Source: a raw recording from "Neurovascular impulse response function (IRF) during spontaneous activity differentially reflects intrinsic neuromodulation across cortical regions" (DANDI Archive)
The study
The authors use widefield imaging of dorsal cortex in awake, head-fixed mice to ask whether the coupling between spontaneous neuronal activity and haemodynamics depends on neuromodulation. Pupil, whisking and body movement track arousal.

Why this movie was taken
It is one of many resting-state recordings, not chosen for what it shows; no stimulus or drug is mentioned. Male Thy1-jRGECO1a mouse Thy1_280, windows over both hemispheres, anterior up (the picture may be rotated or mirrored). Left: population neuronal calcium (jRGECO1a). Middle: norepinephrine (GRAB-NE). Right: total haemoglobin (blood volume, from reflectance). All show the same field as change from each pixel's clip median; brighter is more. Single cells are not resolved. The clip is 0-54 s, 181 frames, from a 10 Hz recording: calcium every 0.3 s, the others every 0.6 s with one interpolated frame between. Images are smoothed and masked; fluorescence is corrected for haemoglobin absorption, but vessel artefacts can remain; motion and bleaching were not corrected for this clip. Scale not recorded. Pupil (recording median 36% of eye diameter) was 35-46% until 50 s, then 50-53%; body movement came in bouts, the largest 2 s mean at 50-52 s.

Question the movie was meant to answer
How do calcium, norepinephrine and blood volume vary across the cortex at rest, and how do they relate to each other and to arousal?

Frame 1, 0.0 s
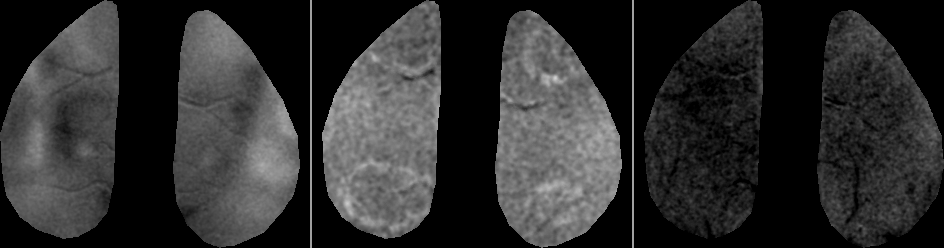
The dorsal cortex of an awake mouse is running without a task, and three linked parts of it are being read at once. Excitatory neurons, mostly pyramidal cells, express jRGECO1a, which reports their pooled spiking and dendritic calcium. Locus coeruleus axons spread across the whole cortex and release norepinephrine, which GRAB-NE senses at the cell surface. Pial and parenchymal vessels set the total haemoglobin. From other work, local activity dilates arterioles within about a second or two. Norepinephrine contracts arteriolar muscle and pericytes, although stimulating the locus coeruleus has lowered cortical blood flow in some studies and raised it in others (PMC12516802). The recording therefore probes whether blood volume follows neurons, norepinephrine or a mix.

At this moment neuronal activity is regional: calcium is raised in lateral cortex of both hemispheres, probably somatosensory, and lower in patches medial to it. The rough match between the two sides probably reflects callosal or shared thalamic drive. Norepinephrine is much more even, as expected from diffuse release, and close to its clip median; its curved rims and vessel-edged lines are more likely residual optical artefact than local release. Blood volume lies below its clip median nearly everywhere, so vessels are relatively constricted or underfilled even over the active lateral cortex. Whether earlier norepinephrine caused this cannot be told from one frame. The pupil indicates moderate arousal.

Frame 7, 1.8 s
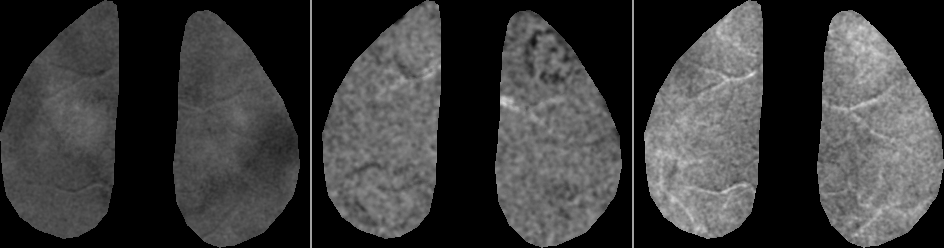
The cortical vasculature refills within about a second while neuronal activity stays low. Lateral calcium falls by 0.3 s in both hemispheres, leaving only weak, shifting patches, including a modest medial one in the left hemisphere. Blood volume stays low until about 0.6 s, then rises almost everywhere, with frontal cortex slightly ahead. Parenchyma fills first and several large surface vessels follow by 1.8 s, perhaps as veins passively receive the added blood, though some branches still lag.

This delay fits dilation driven by the earlier calcium, but the rise is far more uniform than that activity was, so a brain-wide influence probably contributes. Norepinephrine falls by only about 0.3%, a change too small to make eased constriction a strong explanation, and a systemic pressure change is equally open. Norepinephrine-panel vessel lines turn from dark to bright as those vessels fill, and the right frontal rim turns from bright to dark as blood rises, so both are probably residues of blood absorption.

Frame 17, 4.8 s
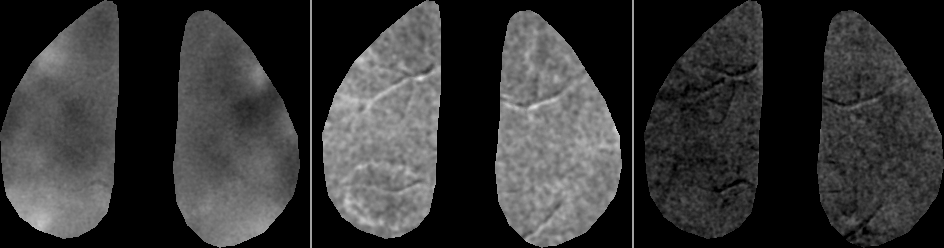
The cortical vessels give back the blood they had just gained: total haemoglobin falls across both hemispheres from 1.8 s, and by 4.8 s the large surface vessels are darker than the parenchyma. Nearly three quarters of the loss is complete by 3.0 s, while norepinephrine drops to its low at 2.4 s and only begins to recover. A norepinephrine rise therefore probably did not start it; recoil after the earlier dilation or a systemic oscillation is likelier. Norepinephrine then climbs unevenly to 4.8 s, so constriction could deepen the small later fall, although incomplete haemoglobin correction could also make the two signals look opposed.

Neuronal activity meanwhile moves between regions. Lateral cortex is active on both sides from about 2.4 to 3.0 s, more strongly in the right hemisphere, where a small anterolateral focus joins it. Anterolateral patches follow from 4.2 s, and posterior cortex of both hemispheres activates at 4.8 s. Blood volume shows no clear matching patches, though any response to the newest activity would still be pending.

Vessel lines in the norepinephrine panel are bright even as those vessels empty, so they do not simply track filling, as my last note implied.

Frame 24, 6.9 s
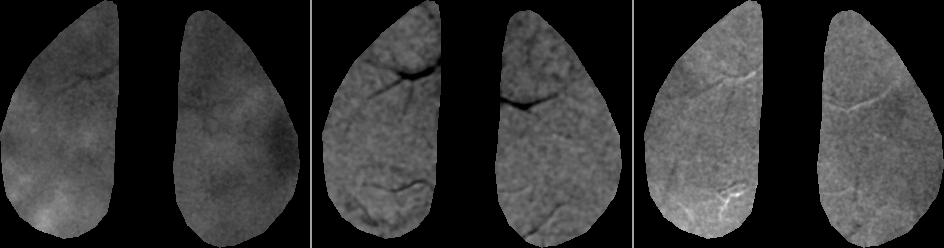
The posterior cortex now shows local neurovascular coupling. Blood volume there begins recovering by 5.4 s, just over half a second after a brief posterior calcium burst at 4.8 s, while central cortex stays low. Everywhere else blood is still low at 6.0 s, lowest in central and anterolateral cortex. It then refills broadly by 6.6 s, frontal cortex a little ahead and lateral and anterolateral cortex last. The matching response left pending in my last note therefore seems to have arrived in posterior cortex, but the frontal and central refill has no such clear calcium match.

A branching vessel in left posteromedial cortex brightens from about 6.0 s and leads its neighbours, probably a dilating arteriole, whereas the larger adjacent vessel, perhaps a vein, lags. A second, stronger posterior calcium surge, greatest on the left at 6.3 s, is too recent to have started this refill, but left posterior blood is already the fullest by 6.6 s, so it probably adds to it.

Norepinephrine falls broadly between 4.8 and 5.4 s, before most of the refill. Eased constriction could help the global rise, but such an even change cannot explain the regional order. The vessel lines in its panel turn dark by 6.6 s, again probably residual artefact.

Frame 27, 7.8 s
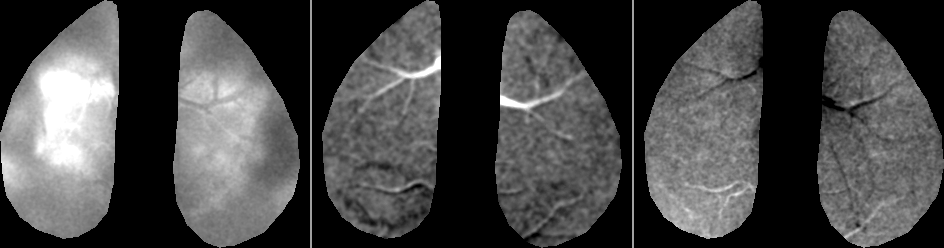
Sensorimotor cortex enters the strongest neuronal surge so far, and the left hemisphere dominates it. By 7.2 s calcium rises in both hemispheres, with separate anterolateral and central patches on the left. By 7.8 s the left patches have intensified into an almost continuous zone from anterior to central cortex, while the right shows a weaker, broader rise and lateral cortex there stays quiet. Body movement averages more than twice its usual level over 6-8 s, so the surge probably accompanies a movement, with local circuits amplifying the drive. Paired bright and dark vessel edges hint at brain motion, but motion would not explain so regional a surge.

Norepinephrine stays below its clip median, so the burst does not begin with a detected surge in it. The earlier refill peaks across both hemispheres at 7.2 s, fullest in left posterior cortex about a second after its 6.3 s surge, and eases by 7.8 s. The sensorimotor burst has therefore not yet raised blood volume, as expected if dilation lags by a second or so. Blood drops in anteromedial vessels and nearby cortex, especially on the right; a venous pressure change or motion is likelier than coupling.

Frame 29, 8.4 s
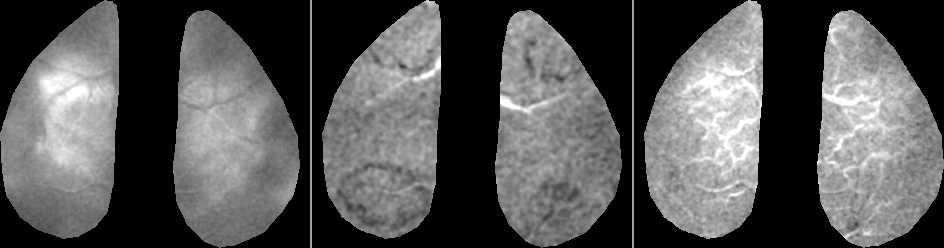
The delayed vascular response to the sensorimotor surge now arrives. Between 7.8 and 8.4 s, blood volume rises across both hemispheres, most strongly over left anterior-to-central cortex, where neurons had been most active. This is about a second after calcium began climbing at 7.2 s, a lag that fits local neurovascular coupling. Winding surface vessels, probably pial arterioles, stand out above the surrounding tissue. They also brighten on the weaker right side, so dilation conducted along vessel walls, right-sided activity or a shared systemic drive may contribute.

The left neurons ease by about a quarter by 8.4 s but remain well above their earlier level, so the vessels fill while the burst is still running.

Norepinephrine rises by about 1% across the cortex, so dilation is not being overridden by any constriction; haemoglobin correction could produce some of that rise. The anteromedial blood drop reverses, with bright vessels beside the former dark lines, suggesting motion or neighbouring vessels rather than lasting emptying.

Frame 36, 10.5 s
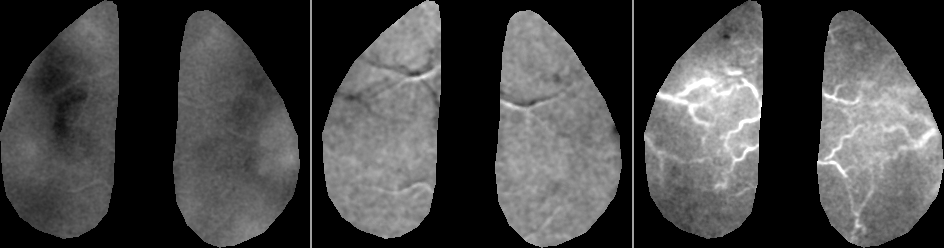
Sensorimotor cortex fires a second, now bilateral burst, then falls into local depression. Calcium peaks at 9.0 s, with the right hemisphere fully recruited and small lateral patches joining, falls to about a third by 9.6 s and is gone by 10.2 s. By 10.5 s the left anterior-to-central zone is darkest in almost the shape of its earlier activity. Inhibition, afterhyperpolarisation or synaptic depression could produce this; haemoglobin residue is less likely, as the dark shape does not follow the vessels. The end of movement may also withdraw drive: body movement was highest so far at 8-10 s and fell near its usual level afterwards. Lateral cortex, especially on the right, is rising again.

Blood volume dips around 9.0 s, least over the left active zone, then rises strongly by 9.6 s, most over left cortex, which was active longest, and on the right by 10.2 s. By 10.5 s the parenchyma recedes somewhat while large vessels stay full.

The norepinephrine signal has climbed with the burst, by nearly 2% from 7.2 to 9.0 s, as the pupil enlarges, so the sensor may be reporting release with movement. It drops at 9.6 s, deepest where left blood volume is highest, so incomplete absorption correction contributes, and it recovers by 10.5 s. Vessels nevertheless fill while it is raised.

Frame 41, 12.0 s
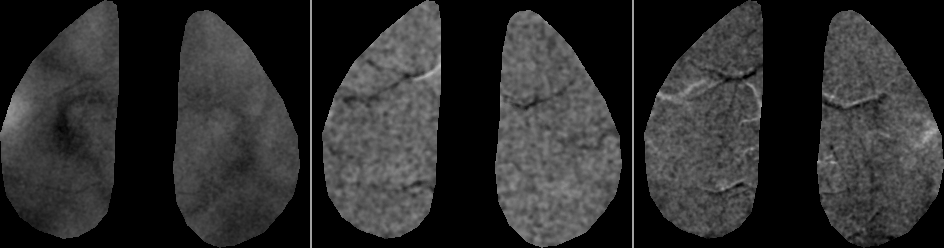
The cortex gives back the blood delivered after the sensorimotor burst, roughly two seconds after its neurons fell quiet. Total haemoglobin drops mostly by 11.4 s, parenchyma first, then pauses. Winding surface vessels fade more slowly. Because these look like the pial arterioles noted earlier, while the straighter, vein-like vessel is dark by 12.0 s, lingering dilation explains them better than downstream drainage. Paired vessel edges around 11.4 s suggest some brain motion.

Norepinephrine recovers from its 9.6 s dip before the blood loss begins after 10.2 s, stays raised to 11.4 s, then falls. That order allows constriction to contribute, but fading of the burst's local dilation explains the loss as well, and incomplete haemoglobin correction could also produce the opposition.

Neuronal activity fragments. Right lateral cortex narrows to a focus at 11.1 s, then goes dark by 11.4 s, resembling the earlier burst-then-depression sequence. Brief, nearly mirrored medial spots at 11.7 s suggest callosal or shared thalamic drive, and left lateral cortex is active by 12.0 s. Left central depression eases by 11.4 s but partly returns.

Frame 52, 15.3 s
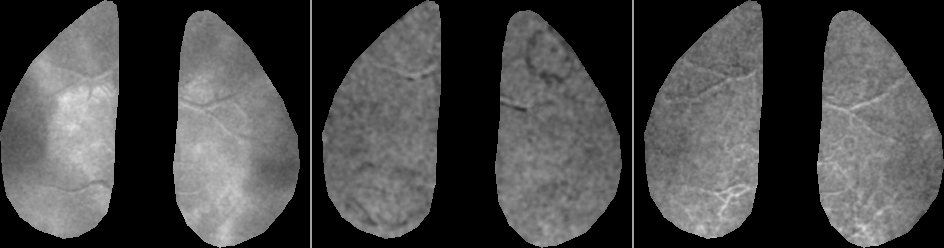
Posterior cortex breaks a quiet spell with a bilateral burst that then engages central cortex. Neurons across nearly the whole cortex are depressed at 13.2-14.1 s, most deeply in the left central zone near 13.8 s, while the animal moves little. Posterior calcium surges by 14.7 s, and by 15.3 s activity is strongest in medial-to-central cortex, while lateral cortex stays quieter on both sides. This sequence suggests a travelling wave or successive thalamic drives; body movement more than doubles in 14-16 s, so movement probably goes with it.

Blood volume pauses until about 12.6 s, falls further to 13.2 s, refills almost uniformly by 13.8 s, before the burst, and eases again to 15.0 s. Local coupling to the burst therefore cannot explain this refill. Norepinephrine rises briefly at 12.6 s and falls to a low at 14.4 s, so release from constriction is plausible; a systemic oscillation or incomplete haemoglobin correction remains possible.

By 15.3 s posteromedial vessels, including the left branching one, fill and nearby parenchyma brightens, while lateral cortex lags. This regional pattern probably marks the start of local dilation.

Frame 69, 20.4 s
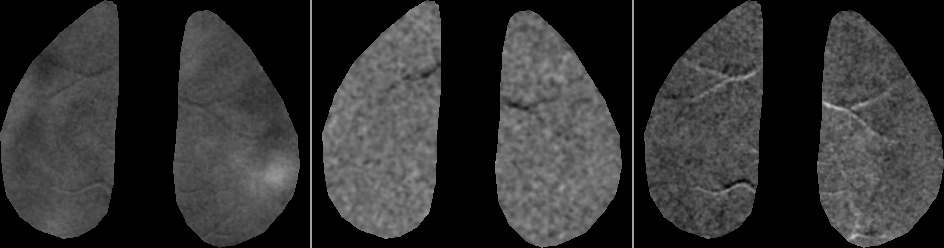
The posterior-to-central burst gets its blood response, while the next burst adds little. By 16.2 s, about 1.5 s after the first posterior surge, winding vessels and parenchyma fill strongly in posterior and medial cortex of both hemispheres, while frontal and lateral cortex lag. This regional match confirms the local dilation suspected at 15.3 s. Posterior neurons fire again at 16.2-16.5 s, most strongly on the right, then go quiet; blood recedes by 16.8 s but only to a raised plateau.

Neurons fire again by 17.7 s, most strongly in a left central arc around a dimmer core, perhaps still depressed from the earlier burst. Activity peaks at 18.3 s and is over by 19.2 s, leaving a right lateral focus by 20.4 s. The animal is moving more than usual through 14-18 s. Blood volume shows no new peak: the plateau holds to 18.6 s, perhaps partly sustained by this burst, then falls through 20.4 s, and the left branching vessel fades, as expected of a constricting arteriole.

Norepinephrine is at or slightly below its clip median while blood falls, so a norepinephrine rise does not explain the loss; fading local dilation is likelier. Its dark posterior patches overlie recently filled cortex, suggesting haemoglobin residue.

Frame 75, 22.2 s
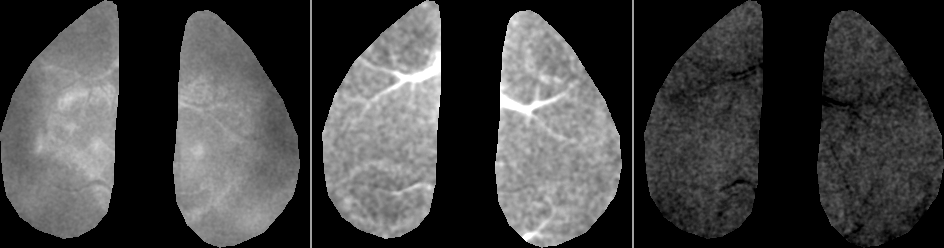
The cortex shifts abruptly into a broad active state. Neurons first fire only local, brief events: the right lateral focus wanes, a left lateral strip flashes at 20.7 s, and nearly mirrored medial spots appear at 21.3 s and return at 21.9 s, again suggesting callosal or shared thalamic drive. By 22.2 s calcium is raised across both hemispheres, most in several left central foci, while lateral cortex lags, especially on the right. Body movement rises to three times its usual level in 22-24 s, so the shift probably belongs to a movement bout.

The norepinephrine signal peaks briefly at 21.0 s, falls back, then climbs everywhere by 22.2 s to its highest so far, though only slightly above earlier peaks. A locus coeruleus burst with movement is possible. Its intensely bright vessels, however, point to a large motion or haemoglobin-correction error within that rise.

Blood volume recovers slightly at 21.0 s, at the norepinephrine peak, then drops almost uniformly by 22.2 s. That is probably too fast and too simultaneous for norepinephrine-driven constriction alone; a pressure change that expels venous blood, or an optical disturbance, could contribute. Any dilation to the new calcium burst is still pending.

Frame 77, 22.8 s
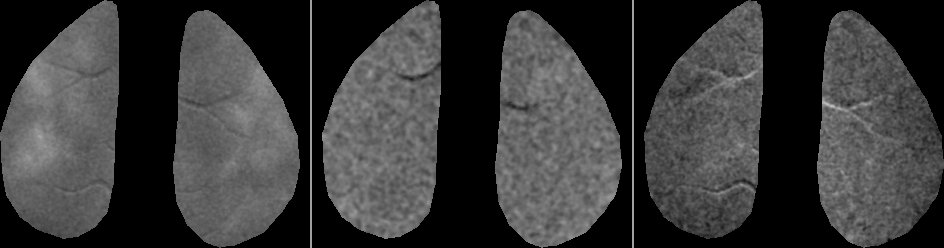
The broad active state proves brief, as neuronal activity moves outward from central toward lateral cortex. The left central foci persist at 22.5 s while right lateral cortex goes darkest. By 22.8 s the central activity has faded, left lateral cortex is strongest and right lateral cortex has recovered to a weaker, diffuse rise. Lateral spread through local connections or a second thalamic drive could produce this sequence, perhaps as limb movement passes into whisking.

The norepinephrine signal collapses to an even level near its clip median by 22.8 s. A receptor-based norepinephrine indicator of a related design switches off over several seconds (PMC13615494), so a rise and collapse within about a second was probably mostly motion or haemoglobin-correction error, and my locus coeruleus burst reading is weakened.

Blood volume rebounds broadly, with branching anteromedial vessels now bright where their norepinephrine-panel lines turn dark. This inversion also favours a transient disturbance. Early dilation after the central burst may contribute, but the rebound does not clearly match that burst's pattern, and left posterior cortex stays low.

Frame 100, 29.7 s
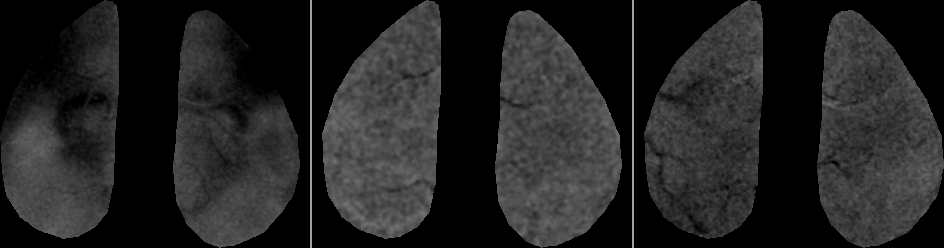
Frontal and anterolateral cortex fall into their deepest and most symmetrical depression so far, after several brief regional bursts. After broad calcium activity at 24.0 s, left posterior neurons fire strongly at 24.6-24.9 s while the left anterolateral-to-central zone goes quiet. A brief bilateral burst at 26.7 s interrupts that quiet, and it returns by 27.6 s. By 29.7 s frontal and anterolateral calcium is very low in both hemispheres, with left lateral cortex least affected. The dark left arc curves around a brighter core much as the 18.0 s burst did, so the same network is probably losing drive; body movement and whisking are at their lowest in 28-30 s. Haemoglobin shows no matching shape.

Local coupling is clear here. At 25.8 s blood fills left posterior cortex and its fine vessels while anterolateral cortex is low, repeating the calcium pattern of about a second earlier. Blood had peaked more broadly and modestly near 24.6 s.

Norepinephrine stays within about half a percent of its median to 28.5 s, then falls by 30 s. Blood recovers at 27.3 s, falls by 28.5 s, and winding vessels darken by 29.7 s as norepinephrine drops, so the loss is better explained by falling neuronal drive than by constriction.

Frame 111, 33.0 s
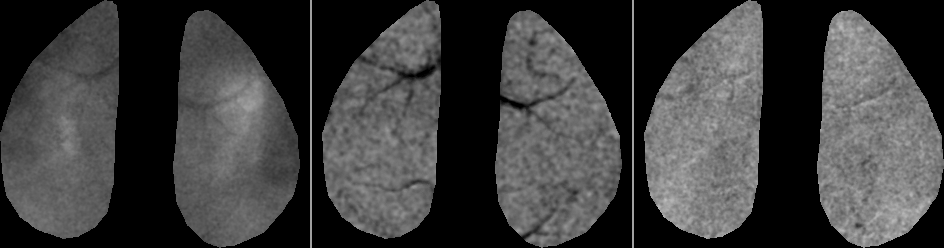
Blood returns across both hemispheres before neurons broadly recover. Between 30.0 and 31.2 s total haemoglobin rises widely while calcium is still low in paired central arcs, so a new burst did not drive it. Lateral and posterior cortex of both hemispheres, where neurons had been least depressed, fill first, and fine branching vessels on the left brighten, probably dilating arterioles. A left anterolateral patch, where neurons had been most silent, lags until about 32.4 s. Local coupling therefore seems to shape a rise with a global cause.

Neurons then reactivate in steps: small right lateral foci at 31.2 s, a strong left anterolateral burst at 31.8 s that lasts a single sample, and by 33.0 s bilateral central activity, strongest in right anterior-to-central cortex while right lateral cortex goes quiet. Body movement picks up in the same 32-34 s.

The norepinephrine signal plunges at 31.2-31.8 s, after the refill began, then rebounds by 32.4 s. So abrupt a swing, with dark vessels, suggests partly motion or haemoglobin-correction error. Blood stays high through the rebound, so simple opposition fails here, although delayed constriction may be pending.

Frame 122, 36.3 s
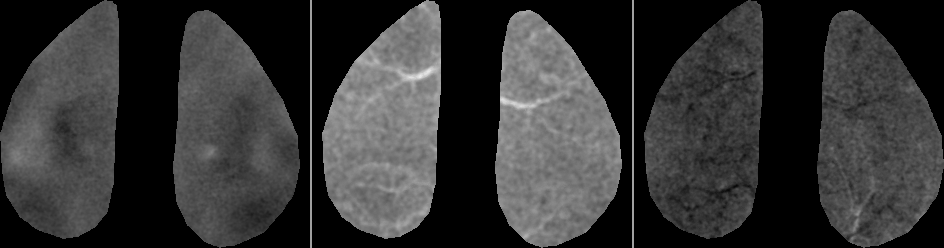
Sensorimotor cortex turns its central activation into a moderate bilateral burst while its vessels are already filling. Calcium peaks from anterior to central cortex at 33.6-34.2 s while lateral cortex stays quiet, especially on the right. Activity then moves outward, as at 22.2-22.8 s: lateral cortex is active on both sides at 35.1 s, a right lateral focus persists at 35.4 s, and by 36.3 s left central cortex is depressed where it had just fired.

Blood volume has climbed steadily since 31.8 s and is already at its broad peak by 33.6 s, with winding, probably arteriolar, vessels bright by 34.2 s, so the burst cannot have started this rise. By 34.8 s central parenchyma in both hemispheres keeps about three times as much extra blood as the quieter lateral cortex, so local coupling probably shapes a widespread rise. Blood then drops well below its median by 36.3 s, sparing a branching right posterior vessel, perhaps a draining vein.

Norepinephrine is lowest at 34.2 s and rises broadly by 35.4 s. Blood was already falling by 34.8 s, so the rise may deepen the loss but probably did not start it. The central norepinephrine dip overlies the fullest tissue, again suggesting haemoglobin residue. The constriction I left pending at 33.0 s did not prevent this filling.

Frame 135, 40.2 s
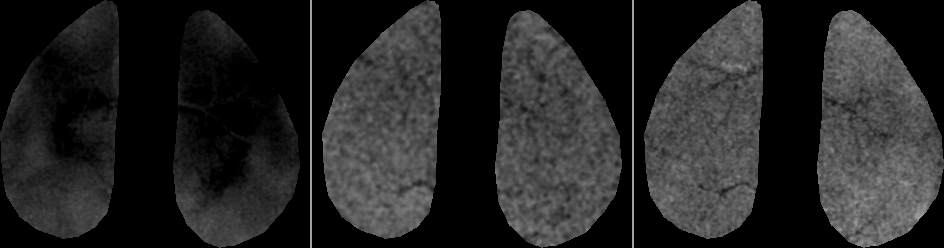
Central sensorimotor neurons fall silent in both hemispheres, deeper than at 29.7 s, while the vessels refill. The left central depression deepens by 36.9 s as activity moves to frontal and lateral cortex; a left anterolateral burst follows near 38.4 s, and activity collapses widely at 40.2 s. The animal is nearly still, with body movement at its clip minimum over 36-40 s, so loss of movement-related drive is the simplest explanation. Haemoglobin residue is an unlikely main cause, since blood peaked at 39.6 s while calcium was higher.

Blood volume falls to its low at 37.2 s, then returns: frontal cortex is above its median by 37.8 s, anterolateral and lateral cortex follow, and the quiet central and posterior cortex fill last before the 39.6 s peak. Local activity therefore probably shapes a largely global rise.

Norepinephrine stays near its median through 39.0 s, then drops by 39.6 s. Refilling therefore starts without any clear release from constriction, though the drop could aid its peak. Paired vessel edges at 39.6 s suggest that motion contributes to that step. The right posterior vessel I called a draining vein fades by 37.5 s and faintly returns during refilling, making that label uncertain.

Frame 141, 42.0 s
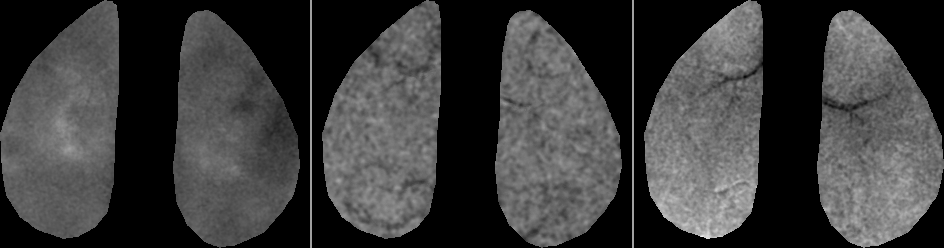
Central sensorimotor neurons escape their long silence by switching abruptly to firing. A brief burst at 40.5 s engages frontal and lateral cortex in both hemispheres but spares the paired central arcs, then dies away. The left arc is still depressed at 41.4 s, yet by 41.7 s much the same arc is raised, and by 42.0 s it holds bright central foci with a weaker partner on the right, while right lateral cortex goes quiet. Returning thalamic or recurrent drive probably reignites a recovered network.

Blood volume falls over central cortex in both hemispheres by 41.4 s while frontal, lateral and posterior cortex keep more, as local coupling to the prolonged central silence predicts. It then rises broadly by 42.0 s, too soon for the new burst to have driven it; the 40.5 s activity may contribute.

The norepinephrine signal dips sharply at 41.4 s and rebounds by 42.0 s. With vessel contrast inverting, this is probably largely artefact. Blood falls centrally during the dip and rises with the rebound, so simple opposition fails again.

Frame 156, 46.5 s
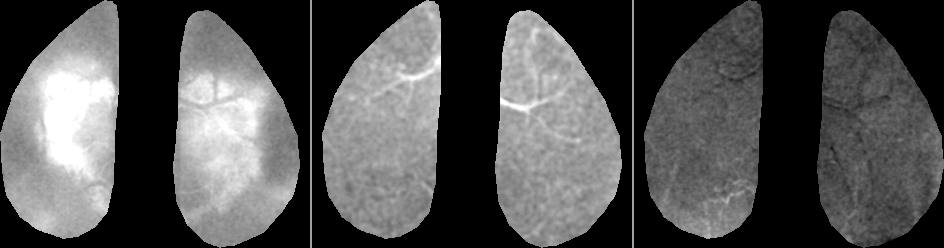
Sensorimotor neurons produce two bursts, the second rivalling the 9.0 s burst on the left but weaker on the right. The network that reignited at 42.0 s builds into a left arc around a dimmer core by 43.5 s, with broad right central activity, then fades through 44.4 s. Left posterior neurons become active from 44.7 s, joined briefly by the right at 45.3 s. By 46.5 s central cortex fires intensely in both hemispheres, most on the left, while right lateral cortex stays quieter. Body movement runs at two to nearly three times its usual level throughout 42-48 s, so both bursts probably accompany movement; vessel outlines suggest some motion or haemoglobin residue.

Blood volume peaks near 42.6 s, before the first burst, then falls through 45.0 s, so that burst gets no clear central response. Posterior branching vessels instead brighten, the right ones by 45.0 s and the left by 45.6 s, probably dilating arterioles. Left posterior blood rises about a second after its neurons; the right vessels brighten before the right-sided calcium flash.

Norepinephrine rises from 44.4 to 45.6 s, dips at 46.2 s, then jumps by 46.5 s, all after blood began falling. It could limit central filling, yet blood partly recovers at 45.6 s as it rises. The response to the second burst is pending.

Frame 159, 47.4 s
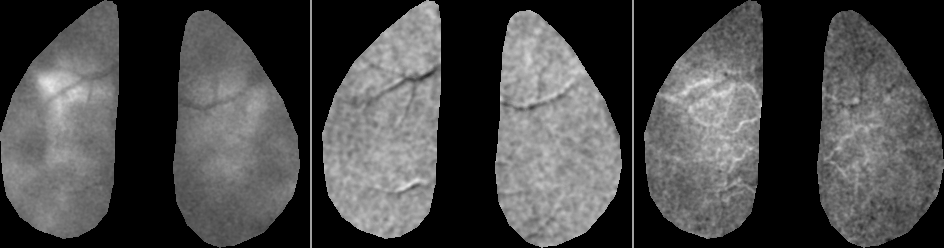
The second burst now gets the local blood response I left pending. Sensorimotor firing collapses quickly: by 46.8 s right-sided calcium has largely faded and the left zone has shrunk to a narrow arc, leaving mainly a left anterolateral focus by 47.4 s. Recurrent excitation probably gives way to inhibition as shared drive ends, while a local left circuit stays active.

Between 46.8 and 47.4 s, blood volume rises most in left anterior-to-central cortex and more weakly in right medial-to-central cortex, matching the burst's left bias about a second later. Winding vessels brighten with the left parenchyma, probably dilating pial arterioles, while frontal and right lateral cortex stay lower, so a purely systemic rise is unlikely.

The norepinephrine signal peaks at 46.8 s, then eases but remains moderate, so any constriction does not prevent this dilation. Its vessels switch from bright to dark, so artefact probably inflates that peak.

